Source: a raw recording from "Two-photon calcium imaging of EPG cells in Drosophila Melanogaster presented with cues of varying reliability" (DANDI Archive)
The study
The authors image EPG neurons, the head-direction (compass) cells of the Drosophila central complex, while head-fixed flies walk on an air-supported ball. They ask how cue reliability shapes the head-direction signal, and how cues are combined and learned. EPG axons tile the protocerebral bridge, a handlebar-shaped row of glomeruli; each half maps the full circle of directions.

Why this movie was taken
It is one of many recordings under different cue conditions, not chosen for its content. An adult female (fly 42, 60D05/GCaMP7f) has a bright stripe and wind together, both in closed loop (moving with its own turns). GCaMP7f brightens with calcium. The bridge runs across the frame. Top: two-photon fluorescence, mean of 12 planes, so depth is lost. Bottom: the same view, rise above each pixel's 20th percentile in the clip; leftover brain movement also shows. 183 frames, 0 to 59.47 s, about 0.33 s apart, three volumes averaged per frame; in-plane motion corrected, smoothed, fixed contrast. The view is rotated and may be mirrored; scale not recorded. Ball heading was logged separately: repeated turns both ways until about 20 s, about 370 degrees of turning from 21 to 24 s, smaller changes afterwards.

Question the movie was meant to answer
Where in the bridge is EPG activity, and does it change over time or with the fly's turning?

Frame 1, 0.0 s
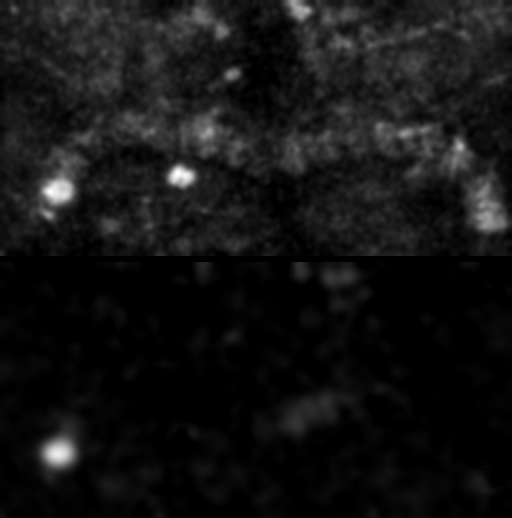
EPG neurons are the fly's compass cells. From other work, each takes input in one wedge of the ring-shaped ellipsoid body and sends an axon to one glomerulus of the protocerebral bridge. Local excitation and broad inhibition keep one group active, a "bump" that self-motion signals shift as the fly turns and that visual and wind inputs anchor to the world. Because wedges project alternately to the two sides, one bump in the ring becomes two in the bridge, one per half. Here stripe and wind both follow the fly's turns, so the test is whether these paired bumps move with heading.

At the start, EPG calcium is concentrated in two places: strongly in a compact spot at the outer end of one half, and weakly in a broader patch just across the midline in the other. Outer on one side with inner on the other is the pairing expected of a single heading, so these are probably its two copies, though the rounded spot could include a cell body. The opposite outer end and a round body below the bridge have bright GCaMP7f but little rise, so their brightness mostly reflects baseline. One frame cannot link this to heading.

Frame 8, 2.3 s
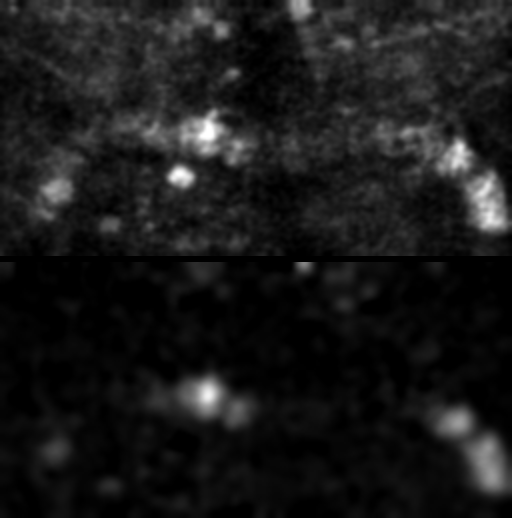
The EPG bump has moved around the compass, and both copies moved together, as expected if they carry one heading. Until about 1.6 s it stayed near its starting place, drifting slightly outward in the midline-side patch and, in the other half, inward from the outer end, then coming back. Within the next 0.7 s, calcium fell at that outer end and rose in the same half's inner glomeruli, while the opposite half's inner patch gave way to its outer glomeruli.

This looks like a jump, but each half maps a full circle, so its two ends represent neighbouring directions and the bump has probably wrapped around. By 2.3 s both copies have advanced the same way along the bridge. The faint remnant at the old site is probably slow calcium and GCaMP7f decay.

A turn probably drove this, through self-motion input and the moving cues, since the fly was turning both ways in this period, but the frames do not show heading. The spot's fading with the bump shows real activity, whether glomerulus or cell body; the round body below the bridge stayed constant.

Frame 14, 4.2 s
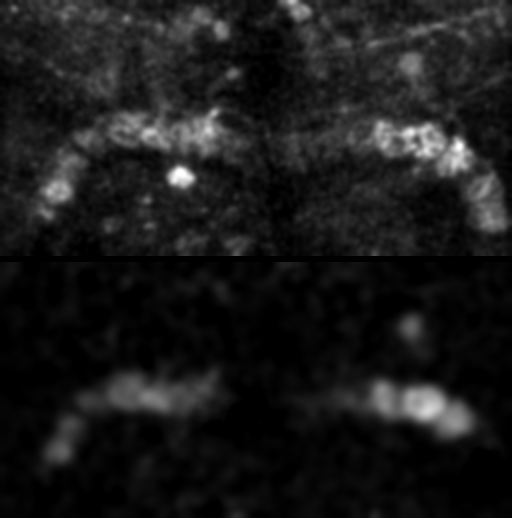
The EPG bump has moved further around the compass, and its two copies still travel together. Until about 3.6 s the bump hovered, with one copy rocking back and forth among the outer glomeruli of its half while the other stayed near the midline. Between 3.6 and 4.2 s activity left that outer end and moved inward, while the midline-side copy spread outward along the other half. The matched shift suggests one updated heading, probably during a turn, and continues the direction inferred for the earlier wrap.

The copies now differ: one is compact and bright, the other weaker and smeared to its outer end. The old remnant there had nearly faded by 3.3 s, so this rise is new activity. The smear may combine a moving bump, slow calcium decay and averaging within the frame, with unequal drive or labelling also possible.

A round body above the compact copy brightened by 2.9 s and stayed up; it is possibly an EPG cell body recruited by the bump.

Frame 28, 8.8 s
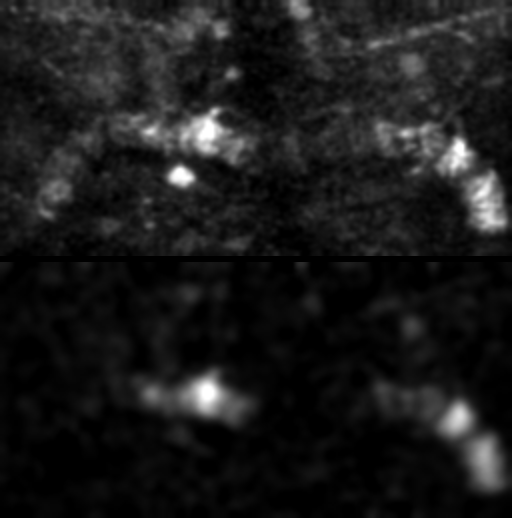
The EPG bump swings back and forth over part of the compass rather than travelling on around it. By 4.9 s both copies reversed the shift seen at 4.2 s: one moved toward the outer end of its half, the other toward the midline. After a brief return at 5.6 s, activity dimmed and stepped back by 5.9 s, then brightened strongly at 6.2 to 7.2 s, reaching nearly a glomerulus beyond its 4.2 s position, and reversed again. By 8.8 s the outer and midline-side pairing resembled that before 3.6 s.

Matched reversals fit one heading estimate updated in both directions. The ball log changes with the same signs but less, 79 degrees at 4.5 s, 107 at 6.0 and 73 at 7.5, against bump swings of 80 to 100 degrees; turns between its 1.5 s samples could make up the difference. In other work bump strength rises with turning [PMC9729112], so the dimming may mark a lull.

The smeared copy reappeared each time the bump returned, with a dim gap inside it. That favours unequal labelling or drive over motion blur alone. The round body above faded steadily even as the nearby bump rebounded, weakening my suggestion that this bump recruited it, unless somatic calcium is slow.

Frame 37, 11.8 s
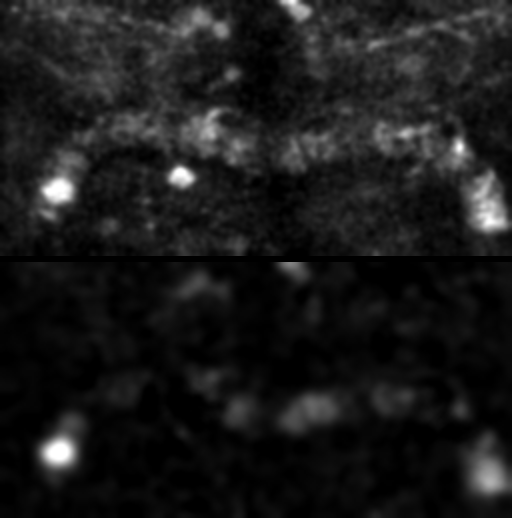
The EPG bump has wrapped back around the compass, undoing the wrap inferred by 2.3 s, and now straddles the map's seam near its starting direction. Until about 9.8 s both copies drifted slightly, one away from the midline and the other inward from its outer end. By 10.5 to 10.8 s they had reversed. At 11.4 s the outermost glomerulus opposite the compact spot more than doubled its signal as its inner neighbour faded. By 11.8 s activity had collapsed at the former midline-side peak, surged at that half's outer end and risen more weakly just across the midline.

Activity at both ends of each half is what a single bump lying over the seam should give. The opposite outermost glomerulus rose rather than faded during the step, so it is not just a slowly decaying trail. The bump moved back by about 90 degrees, and logged heading fell 77 degrees between 10.5 and 12.0 s, so a turn probably drove it through self-motion input and the moving cues.

The compact spot's return from baseline in one frame favours a glomerulus over a cell body. Its repeated pairing with the midline-side patch supports a stable two-copy map.

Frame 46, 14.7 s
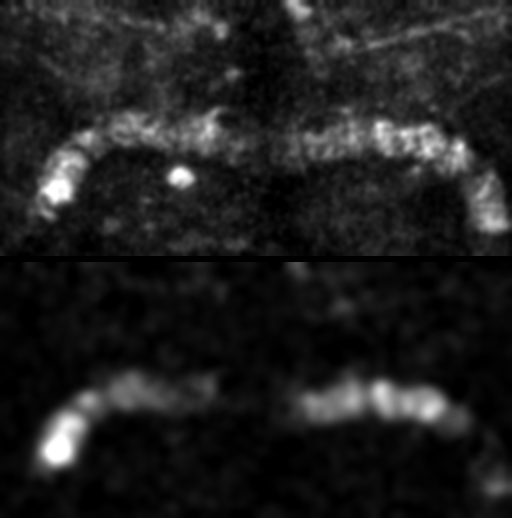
The EPG bump weakened over the seam, stepped back off it, and then shifted rapidly out and back. The straddling pattern persisted through 12.4 s and all active sites dimmed by 12.7 s. By 13.1 s the opposite outer end was silent and activity lay in the outer glomeruli of the compact-spot half and a broad inner-to-middle stretch of the other half, a backward step of about two glomeruli, strengthening by 13.7 s. By 14.4 s activity had come forward to the first half's inner glomeruli and the other half's outer end. At 14.7 s it was back near the earlier pairing, slightly further inward in one half and outward in the other, with total calcium about doubled.

The matched changes support one shifting estimate. Quick opposite turns are a likely driver, but the ball log has heading only 14 degrees further back at 13.5 than at 12.0 s, less than the bump's step, so a turn of the logged size does not fully account for it. The 14.7 s breadth may partly reflect movement within the averaged frame, but similar breadth at 13.1 and 13.7 s suggests a genuinely wide active group.

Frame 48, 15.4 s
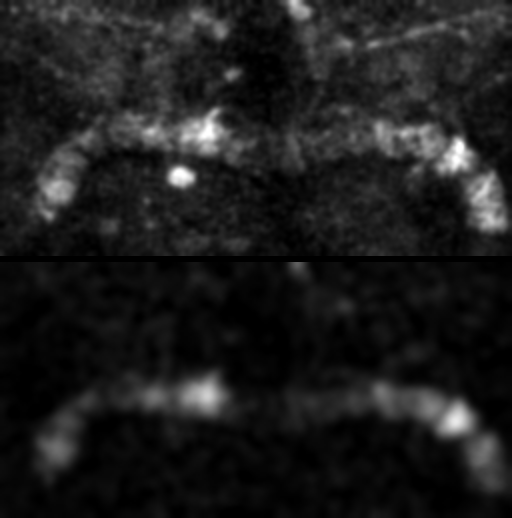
The EPG bump has swung again, to a pairing like the one at 14.4 s but one to two glomeruli further from the seam. Calcium at the compact-spot half's outer end fell at 15.0 s and again by 15.4 s, while that half's inner glomeruli rose to become its peak. In the other half, activity left the inner glomeruli and stepped outward through neighbours to the outer portion. At 15.0 s almost the whole bridge was active, so old calcium probably lingered while new activity built up.

The graded shift in the second half favours a bump moving backward over a jump there. The first half mostly traded signal between its ends, with only dim activity between, so the route is unclear: a crossing through weakly driven or labelled glomeruli, or a wrap across the seam. The fly was turning, since logged heading rose from -25 degrees at 13.5 s to 63 at 15.0 s. That net forward turn fits where the bump ended better than the backward path, and the log is too sparse to choose between routes. The round body below the bridge stayed steady, so this is not a general brightness change.

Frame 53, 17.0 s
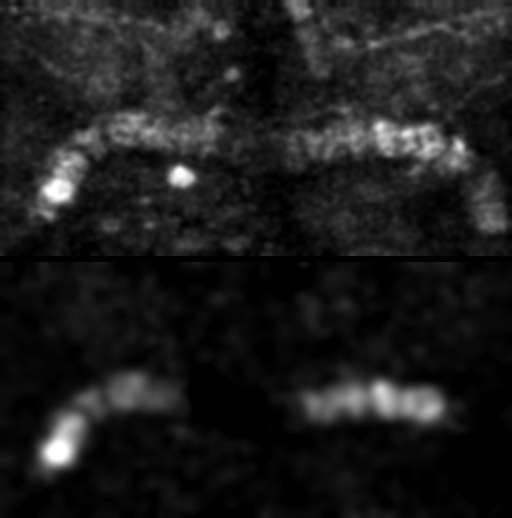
The EPG bump has swung forward again, reversing the graded shift seen by 15.4 s, and both copies again move the same way along the bridge. In the compact-spot half, activity left the inner glomeruli and retreated outward to the middle while the outer end brightened. In the other half, the outer end fell silent and activity spread inward through neighbours, reaching well toward the midline by 17.0 s. Most of the shift came by 16.0 s. The bump then hovered, with a slight step back at 16.3 s, before advancing inward and strengthening.

The orderly walk in one half favours crossing the middle of the map. What drove it is uncertain. Logged heading fell from 63 to 17 degrees between 15.0 and 16.5 s, opposite in sign to a bump advance of roughly 145 degrees between 15.4 and 17.0 s. Either quick turns fell between the log's samples or the compass estimate departed for a time from heading on the ball.

The compact-spot half still shows a bright outer end and dim bend, as at 4.2 and 6.5 s. Repetition at this position, even during the hover, suggests uneven labelling or drive rather than blur or two competing bumps.

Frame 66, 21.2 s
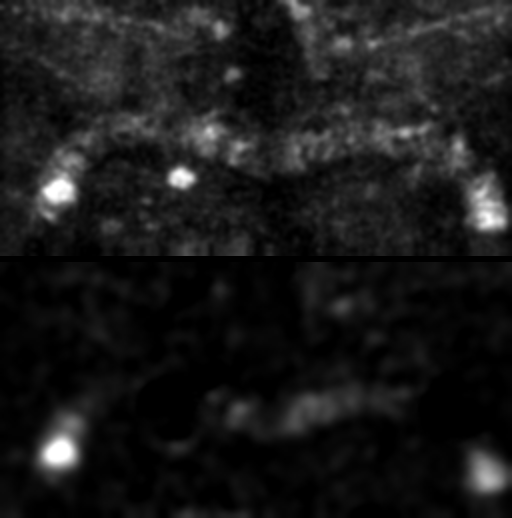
The EPG bump has moved to the seam of the compass map, so each copy now appears at both ends of its half. It first made a brief trip this way: by 17.6 s calcium had fallen along the middle of both halves and risen at the previously silent outer end. By 18.3 s it was back. The bump then strengthened and drifted gradually, inward in one half and outward in the compact-spot half, through 20.6 s. Dimming at 19.9 s also affected the round body, so brain movement contributed.

Between 20.6 and 21.2 s the middle glomeruli quietened, both outer ends were active, and weaker signal flanked the midline. This is the straddling pattern seen around 12 s, and it supports neighbouring directions at the two ends of each half. The ball log puts a turn of about 370 degrees from 21 s, so this step may be its start, driven by self-motion and the moving cues; one time point cannot show that the bump follows it.

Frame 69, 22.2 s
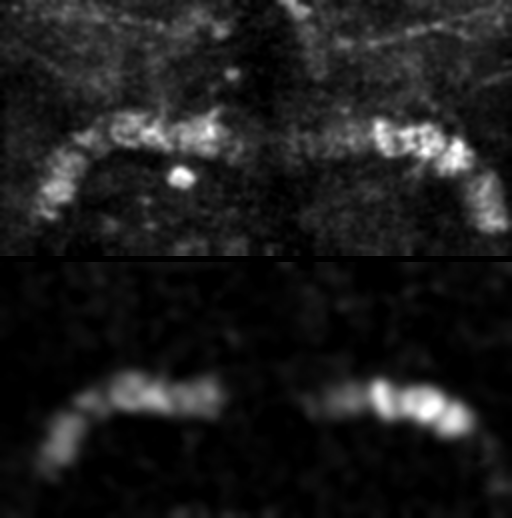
The EPG bump has passed through the seam and travelled well into the middle of the compass, with both copies moving the same way along the bridge. By 21.6 s low activity reached across nearly the whole bridge while the compact spot began to fade. By 21.9 s one copy had re-emerged in that half's inner glomeruli and the other spanned the opposite outer end. By 22.2 s the first had spread outward and the second inward, where three neighbouring glomeruli fired strongly and the outer end fell silent.

This continues the drift seen before the seam, which supports a true wrap: the bump leaves one end of a half and re-enters at the other. Covering roughly half the map in 1 s fits the logged large turn, probably through self-motion and moving cues, though the frames cannot match it to heading. The broad low activity at 21.6 s probably mixes fast movement, slow calcium decay and frame averaging. The half with the compact spot again looks smeared, with its dim bend, as at 4.2 s.

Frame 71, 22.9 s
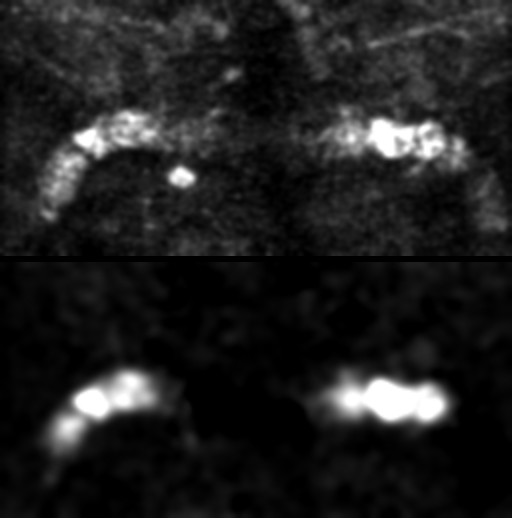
The EPG bump keeps moving the same way through the middle of the compass, now as two stronger, more compact copies. In the compact-spot half, the innermost glomeruli fell nearly silent while activity moved outward into the bend, which became that half's peak by 22.9 s. In the other half, the outermost of the three active glomeruli faded as the inner ones strengthened toward the midline. The shift is only a glomerulus or two, slower than the preceding second. It falls within the logged large turn, which probably drives it; stronger bumps during turning are known from other work, but less blurring as the bump slowed could also contribute.

The compact-spot half's outer end dimmed by 22.5 s, then its upper part brightened: probably old calcium decaying before the bump's leading edge arrived.

Correction: the bend can respond strongly, so weak labelling there cannot by itself explain its earlier dimness; the smear at 22.2 s was probably partly leftover calcium.

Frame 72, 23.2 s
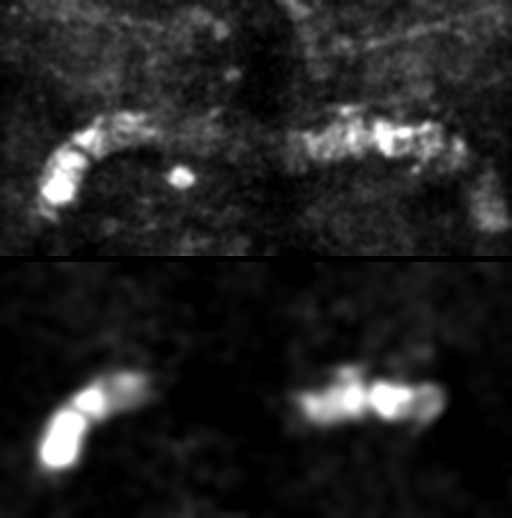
The EPG bump has advanced another glomerulus or two in the same direction and is nearing the map's seam again, having covered most of the compass since it straddled the seam at 21.2 s. In the compact-spot half, calcium surged through the outer glomeruli, which now outshine the bend, while the glomeruli inside the bend faded. In the other half, the outer active glomerulus dimmed and inner ones filled in toward the midline. This supports the earlier reading that the outer end's brightening at 22.9 s was the bump's leading edge.

Nearly one circuit in 2 s fits the logged turn of about 370 degrees, probably through self-motion input and the moving cues, though the match is only in rough size and timing. The copies differ: the second is broader, and its peak still sits at the earlier site. Slowly decaying calcium probably holds the signal behind the advancing front, with unequal drive also possible. The round body below stayed steady, so the surge is local.

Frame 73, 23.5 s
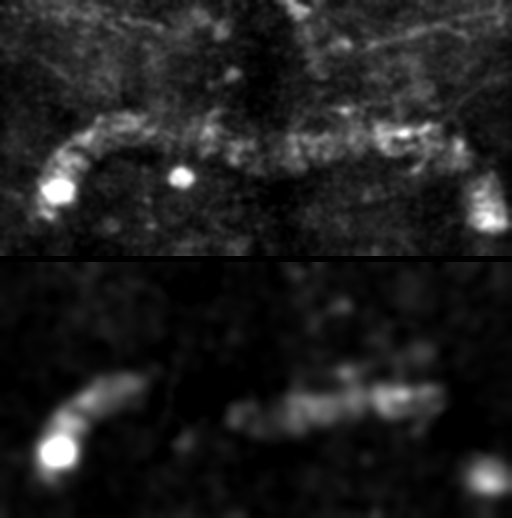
The EPG bump has reached the seam of the compass map again, completing about one circuit since it straddled the seam at 21.2 s. In the compact-spot half, calcium drained from the bend and outer-middle glomeruli, leaving the outermost spot as the lone strong peak. In the other half, the middle glomeruli dimmed sharply, weak activity reached the midline, and the previously silent outer end lit up. Activity leaving one end of that half while appearing at the other is the wrap expected of a circular map, continuing the same direction of travel.

One circuit in about 2.3 s agrees with the logged turn of about 370 degrees, the best evidence so far that the bump follows turning, though the frames lack heading itself. The low, broad signal trailing through the second half resembles 21.6 s and is probably decaying calcium. The round body below stayed bright, so a general loss of signal is unlikely.

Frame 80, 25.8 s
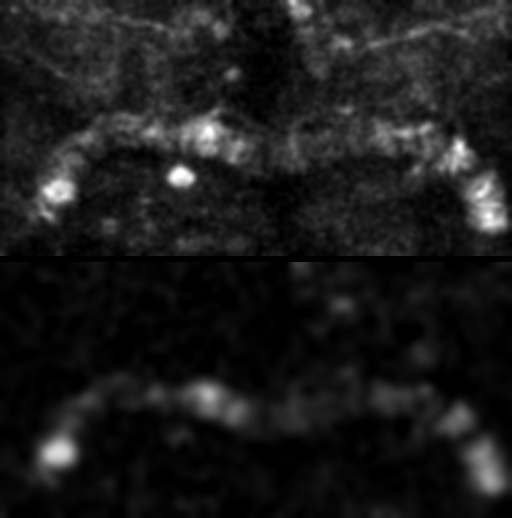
The EPG bump straddled the map's seam, stepped back as the logged large turn ended, and then probably crossed the seam again. At 23.9 s the opposite outer end strengthened and calcium rose just inside the midline in the compact-spot half, completing the straddling pattern. By 24.2 s activity was back in the other half's middle, its outer end fading. By 24.8 s it had edged further outward there, with the outer end silent, while the compact-spot half's bend stayed active. The bump had by then retreated about 130 degrees, roughly three glomeruli. Logged heading also reversed between 24.0 and 25.5 s, but only by 29 degrees net, so a larger quick turn between samples, an overshoot of the estimate or a correction by the cues remains possible.

By 25.2 s activity spread back toward the midline, then weakened. By 25.8 s the compact-spot half peaked again near the midline and the other half in its outer two glomeruli. Faint signal at that outer end by 25.5 s favours a wrap, but a quick crossing through the middle remains possible. The dimmer copies and lingering compact spot may reflect movement within the averaged frame and slow calcium decay.

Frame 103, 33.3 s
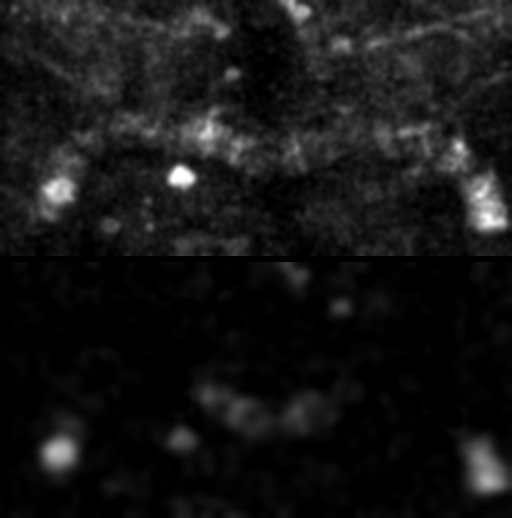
The EPG bump moved on, settled for several seconds while weakening, then stepped backward onto and past the map's seam. By 27.1 s the compact spot had faded as activity spread outward from the midline in that half and inward from the outer end in the other, continuing the earlier forward direction. Both copies then held nearly the same glomeruli until 30.7 s while mean bridge calcium halved. Logged heading stayed at 417 to 418 degrees from 27 to 30 s. A held bump at constant heading is what a compass should show, and EPG activity is known to be weaker when turning is slow [PMC9729112].

At 31.0 to 31.4 s the bump reached the seam, with the opposite outer end and the glomeruli beside the midline active. At 31.7 s the compact spot surged. At 32.0 s some activity briefly reappeared at the old sites, but by 32.7 s the spot and the glomeruli just across the midline dominated, about 140 degrees behind the hold. By 33.3 s the bump had come forward again to straddle the seam. Logged heading fell 37 degrees between 30 and 33 s, so the retreat has the sign of the fly's turn but is larger.

The round body and structures outside the bridge also brightened, probably brain movement, which cannot explain opposite changes within the bridge.

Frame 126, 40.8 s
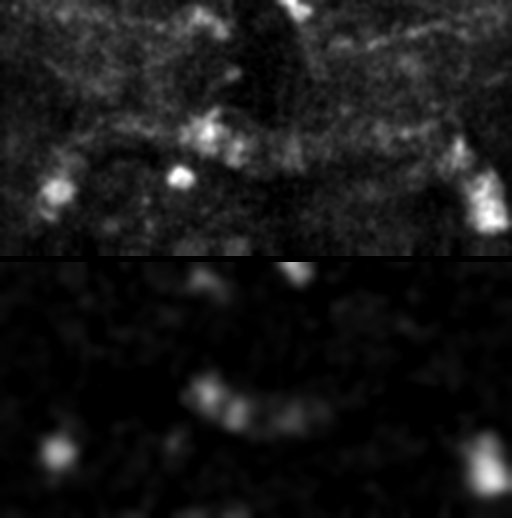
The EPG bump now lingers around the seam of the compass map, rocking across it by about a glomerulus. By 34.6 s it had stepped forward. The compact spot nearly faded while that half's inner glomeruli surged, and the other copy left the midline for the two outer glomeruli of its half. At 35.6 s the spot and the weak signal across the midline returned, with dim activity still spread over the forward sites. By 36.3 to 36.9 s both had gone again and the forward sites dominated; the spot lost most of its signal within 0.7 s.

From 37.3 to 38.6 s the end and midline sites stayed active together. Given that quick fading, their joint activity fits one bump held at the seam better than a decaying trail. It then stepped back, with the spot peaking at 39.2 s, swung forward at 39.9 s, when the spot vanished and the glomeruli beside it across the seam surged, and had returned to the seam by 40.2 to 40.8 s.

Logged heading stayed within 407 to 415 degrees from 34.5 to 39.0 s and reached 433 at 40.5 s. The bump is therefore held near one direction, and its rocking reflects either small turns missed by the log or fluctuation of the estimate.

Structures above the bridge brightened as the round body's rise weakened, probably slow brain movement.

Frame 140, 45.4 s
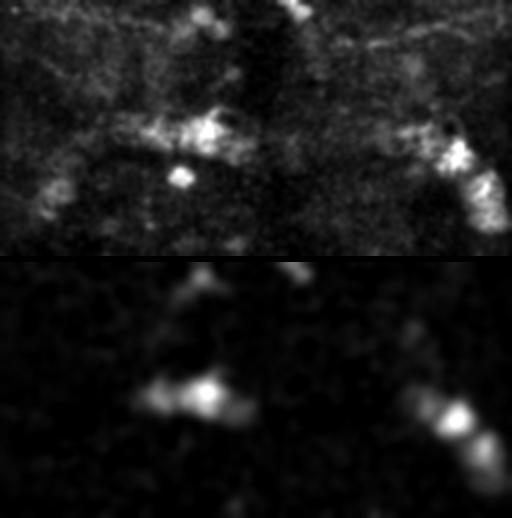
The EPG bump keeps rocking across the seam of the compass map, then moves off it in the forward direction. By 41.2 to 41.5 s it stepped back: the compact spot and the glomeruli just across the midline strengthened while the other site in each half dimmed. By 42.5 s this reversed, with the spot almost gone and activity entering the second glomerulus from the opposite outer end. The bump slid back over 43.1 to 43.8 s, then advanced again. By 45.4 s calcium had spread outward in the compact-spot half, while the other half's peak had moved one glomerulus inward from its end.

The two ends of each half trade activity without the middle lighting up, strong support for wrapping. The spot's near loss within 1 s also supports reading longer joint activity as a held bump. Small alternating turns probably drive the later steps through self-motion and cue inputs: logged heading fell from 448 degrees at 42.0 s to 408 at 43.5 s and rose to 446 at 45.0 s, matching the bump's backward and forward steps in sign and rough size.

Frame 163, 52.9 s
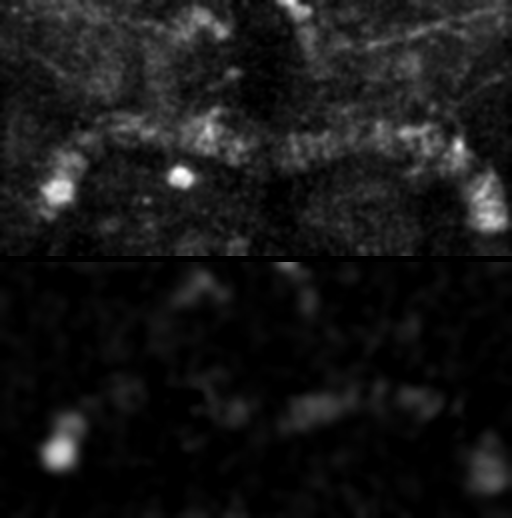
The EPG bump hovered just beyond the seam of the compass map for about 7 s, then stepped abruptly back over it. By 46.4 s it had stepped back: the opposite half's peak moved to its outermost glomerulus, and the innermost glomerulus of the compact-spot half strengthened. It moved forward again by 48.0 to 49.0 s, back at 49.7 s and again at 50.6 to 51.0 s, and forward once more by 51.3 to 52.0 s, each swing only about one glomerulus and matched in both copies. At 52.3 to 52.6 s both copies weakened and slid toward the seam. Between 52.6 and 52.9 s both sites collapsed, while the compact spot and its inner neighbour surged and broader, weaker activity appeared across the midline.

The slide toward the seam, and signal left at the opposite outer end, make a backward wrap of about 70 degrees the simplest route. The earlier small swings fit logged changes of 10 to 20 degrees. The abrupt step does not: logged heading rose slightly, from 443 to 457 degrees, between 51.0 and 52.5 s, so the log shows no backward turn leading up to it. The weak, smeared second copy may reflect averaging during movement or unequal drive; the steady round body argues against general signal loss.

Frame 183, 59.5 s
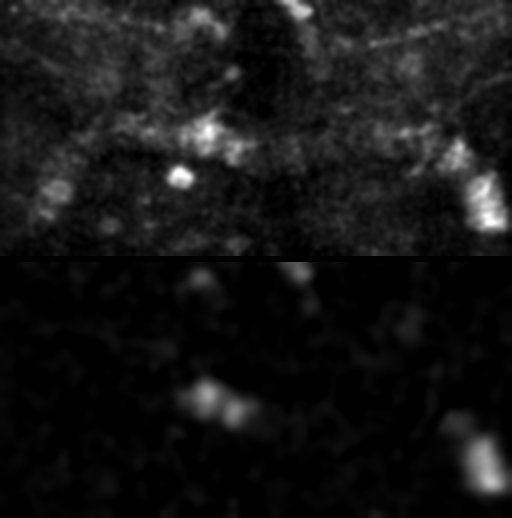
The EPG bump stayed behind the seam for about 2 s, then returned across it and settled where it had been before. From 53.9 to 54.6 s it moved further backward: the compact spot was strong, dim activity reached the bend, calcium stretched across the inner and middle glomeruli of the other half, and the opposite outer end fell silent. At 54.9 s the spot halved, the opposite outer end returned and both sides of the midline were weakly active, the straddling pattern. By 55.2 s activity lay in the compact-spot half's inner glomeruli and the other half's outer ones, so the return ran forward over the seam. For a single frame at 55.5 s both copies appeared in the middle of the map, and by 55.9 s they were back near the seam; the route of that brief excursion is unclear.

Logged heading was 457 degrees at 52.5 s, 455 at 54.0 and 445 at 55.5, while at 54.0 s the bump lay about 140 degrees behind its usual alignment. The compass estimate therefore probably departed briefly from heading on the ball, then recovered, perhaps pulled back by the stripe and wind, unless two fast opposite turns fell between samples.

From 56.2 s the bump held its place, dimming by 58.5 s and partly recovering, as logged heading changed by less than 20 degrees.

